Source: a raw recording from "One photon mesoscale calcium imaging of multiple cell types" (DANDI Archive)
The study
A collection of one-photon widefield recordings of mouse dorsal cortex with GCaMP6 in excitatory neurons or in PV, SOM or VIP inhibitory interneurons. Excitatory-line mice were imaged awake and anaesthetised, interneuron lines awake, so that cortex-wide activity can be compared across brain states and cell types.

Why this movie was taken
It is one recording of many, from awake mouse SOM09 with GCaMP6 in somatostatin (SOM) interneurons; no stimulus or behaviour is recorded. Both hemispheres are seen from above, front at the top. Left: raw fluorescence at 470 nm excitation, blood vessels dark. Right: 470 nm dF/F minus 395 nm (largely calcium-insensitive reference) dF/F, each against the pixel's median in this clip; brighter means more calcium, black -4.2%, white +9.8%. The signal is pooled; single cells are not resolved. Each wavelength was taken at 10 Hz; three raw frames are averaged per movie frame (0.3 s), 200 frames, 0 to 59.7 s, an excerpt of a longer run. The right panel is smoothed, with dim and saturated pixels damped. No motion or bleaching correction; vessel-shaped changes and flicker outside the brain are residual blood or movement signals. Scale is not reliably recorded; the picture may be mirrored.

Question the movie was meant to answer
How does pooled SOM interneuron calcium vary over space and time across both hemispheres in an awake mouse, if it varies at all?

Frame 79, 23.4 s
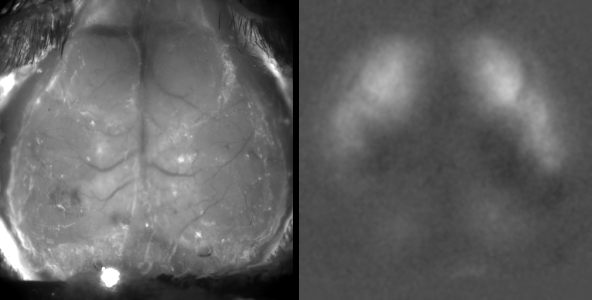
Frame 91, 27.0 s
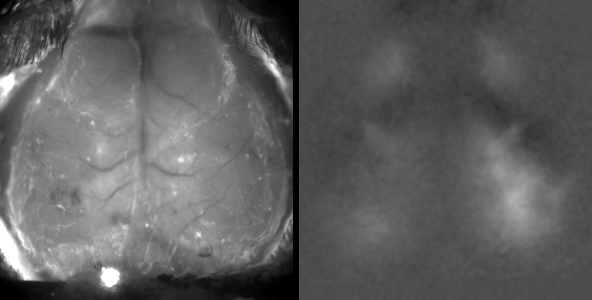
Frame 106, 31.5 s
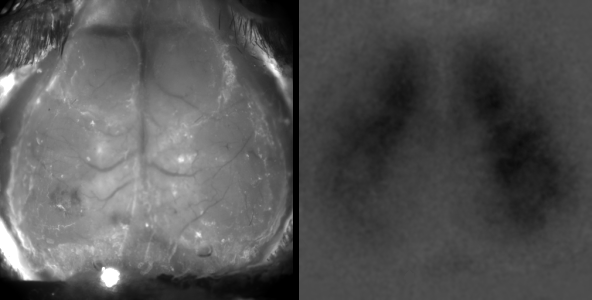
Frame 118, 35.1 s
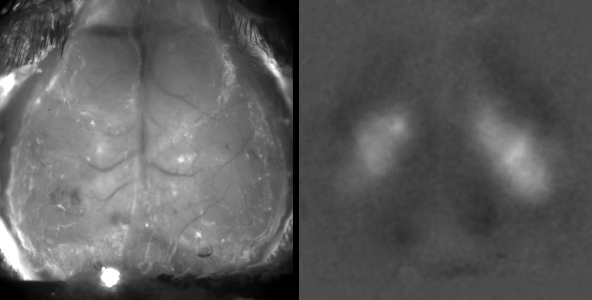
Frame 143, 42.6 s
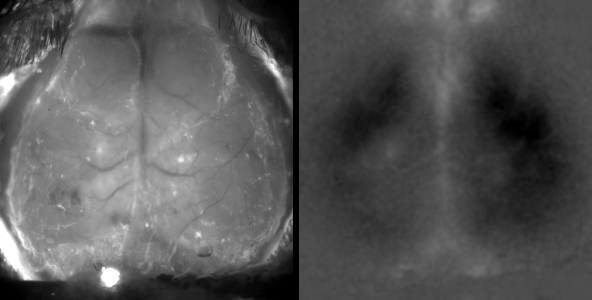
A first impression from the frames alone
Opposite SOM changes meet at a recurring oblique border and can take either sign. SOM interneurons ahead of the border are low while those just behind are active at 39.0, 45.9-46.2, 51.3 and 59.7 s. The arrangement reverses at 23.7, 49.5 and 57.0 s, with frontal bands active and lows directly behind. The notes describe single sharp borders; what deserves a second look is that a similar border serves both polarities. This looks like competition between two adjacent territories on top of a shared rise and fall. Long-range drive to one and VIP-mediated SOM inhibition in the other would do this. An alternative is that median normalisation and reference subtraction sharpen the low side; the notes find the reference supplies much of the low at 59.7 s.

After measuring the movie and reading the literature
Front-back SOM opposition is brief, ordinary regional difference
In one awake mouse, inhibitory-cell activity in frontal and more posterior cortex is sometimes briefly opposite in sign, in either direction, but the two areas mostly rise and fall together, and the opposite moments are no more common than their shared correlation predicts.

First, what could not be tested or went against a clean verdict. VIP cells were not recorded in this mouse, nothing was perturbed, and there is no atlas, so neither the proposed mechanism nor the motor-somatosensory label can be tested. The crossing position does not differ between polarities (p=0.80, few bouts), as the reader said. Partial correlation across the border is negative (-0.27 to -0.36, or -0.07 to -0.19 with the other hemisphere as global signal).

What is seen: frontal SOM signal low with the cortex behind high, and the reverse. In 470 nm without the reference this holds in 7 of 8 named frames on the right, 3 of 8 on the left and 2 of 8 in both. Over 200 frames it is 27 right and 3 left at 0.7%, or 17 and 0 in 470 nm alone. Thus 'in both hemispheres' is only partly right.

What does not hold is competition. The strips rise and fall together (r +0.52 and +0.66; 470 nm +0.50 and +0.58). Surrogates that keep only spatial modes and variances give as many or more opposed frames and the same overlap of the two polarities, and the same scatter of the crossing (SD 16.4 against 16.6 px). So the shared 'border' is what a regional mode produces, since any mode about zero takes both signs. These surrogates preserve covariance, so a competition that only lowers a positive correlation is not excluded.

Processing matters. The right frontal low at 59.7 s comes from the reference. With a 20th-percentile baseline the right count falls from 21 frames to 2, and to 0 in 470 nm: 'low' mostly means below this excerpt's median, not suppressed. Three-frame averaging, smoothing and light scatter would raise correlations and blur borders (inference); raw frames were not available.

The best account is a shared rise and fall (62% of variance) plus a weaker frontal-posterior mode (15%). Of five other movies, SOM11 and, in the difference signal, excitatory SLC11 show a similar two-polarity layout. None of the six exceeds its surrogate range. SOM11 alone has slightly negative raw r in both held-out halves, within its shift null. These are single one-minute clips, so no claim is made for SOM cells in general.

The record reports nothing on this and its paper was not found. The nearest paper opened, PMC3024435, already describes frontal-against-sensory modes in mouse cortex and warns that global mean removal enforces anticorrelation. What remains is the appearance of such a mode in pooled SOM calcium.

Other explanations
1. Local competition or VIP-mediated inhibition: predicts raw anticorrelation or excess opposed frames; neither seen. For it: residual partial correlation of -0.07 to -0.19, and competition hidden under shared drive would look the same. VIP was not recorded in this mouse and nothing was perturbed, so the mechanism is untested. 10%.
2. Reference subtraction or median baseline as sole cause: the reference makes the right low at f200 and roughly halves or more the opposed frame count when removed (27 to 17 right, 3 to 0 left); the median baseline sets most of the sign reversals (21 to 2 with a 20th-percentile baseline). Real contributors; the regional difference itself survives in 470 nm. 7%.
3. Fixed areal border (M1/S1): no difference in crossing position between polarities is for it; travel within bouts, and local-similarity maps without one continuous seam (by eye), are against. No atlas registration possible. 2%.
4. Haemodynamics or movement: the implied 395 nm signal is diffuse or midline- and vessel-shaped, unlike the oblique bands. 1%.

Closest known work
Nearest opened: PMC3024435 (passages read). Intrinsic-signal imaging in mice; singular vectors include a frontal/cingulate network anticorrelated with bilateral sensory areas and a retrosplenial one opposed to sensory areas; it warns that global mean removal enforces anticorrelation. Same: a bilateral frontal-against-sensory leading mode. Differs: haemodynamic signal, global signal regressed, not SOM cells; here raw r is positive. Left as new: only that a similar mode shows in pooled SOM calcium of this mouse.
PMC9687960 (passages read): widefield review; says PCA/SVD components can be delocalised and hard to interpret. Nothing on SOM opposition in the passages returned.
PMC10764905 (opened; search words gave no match): widefield calcium with fMRI in excitatory cells; abstract only seen.
PMC11116703 (abstract only): group ICA of widefield imaging awake and anaesthetised. PMC5328594 (abstract only): spontaneous mesoscale motifs.

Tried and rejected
Fixed strips across the border (positive r). Scan of 13 offsets x 5 angles (lowest r 0.62), a weak test because strips 8-22 px each side of the line share smoothing and scattered light. Local-similarity maps (no single seam, judged by eye). Lagged correlation (peak at 0-1 frame, r 0.50-0.67). Partial correlation (negative; random pairs at similar distance span -0.48 to 0.71 at the 5th-95th percentiles, 470 nm -0.50 to 0.73, so the border pair is low but not outside). Split-half PC2 poles (0.65, 0.37). Covariance-matched surrogates over the map, on strips at three thresholds and in all six movies. My first report called the scatter evidence that the border moves freely; a check shows it matches the surrogate, so that is withdrawn. Panel alignment best at zero shift. Not run: atlas registration, VIP or excitatory signal in the same animal, behaviour, full-length runs.

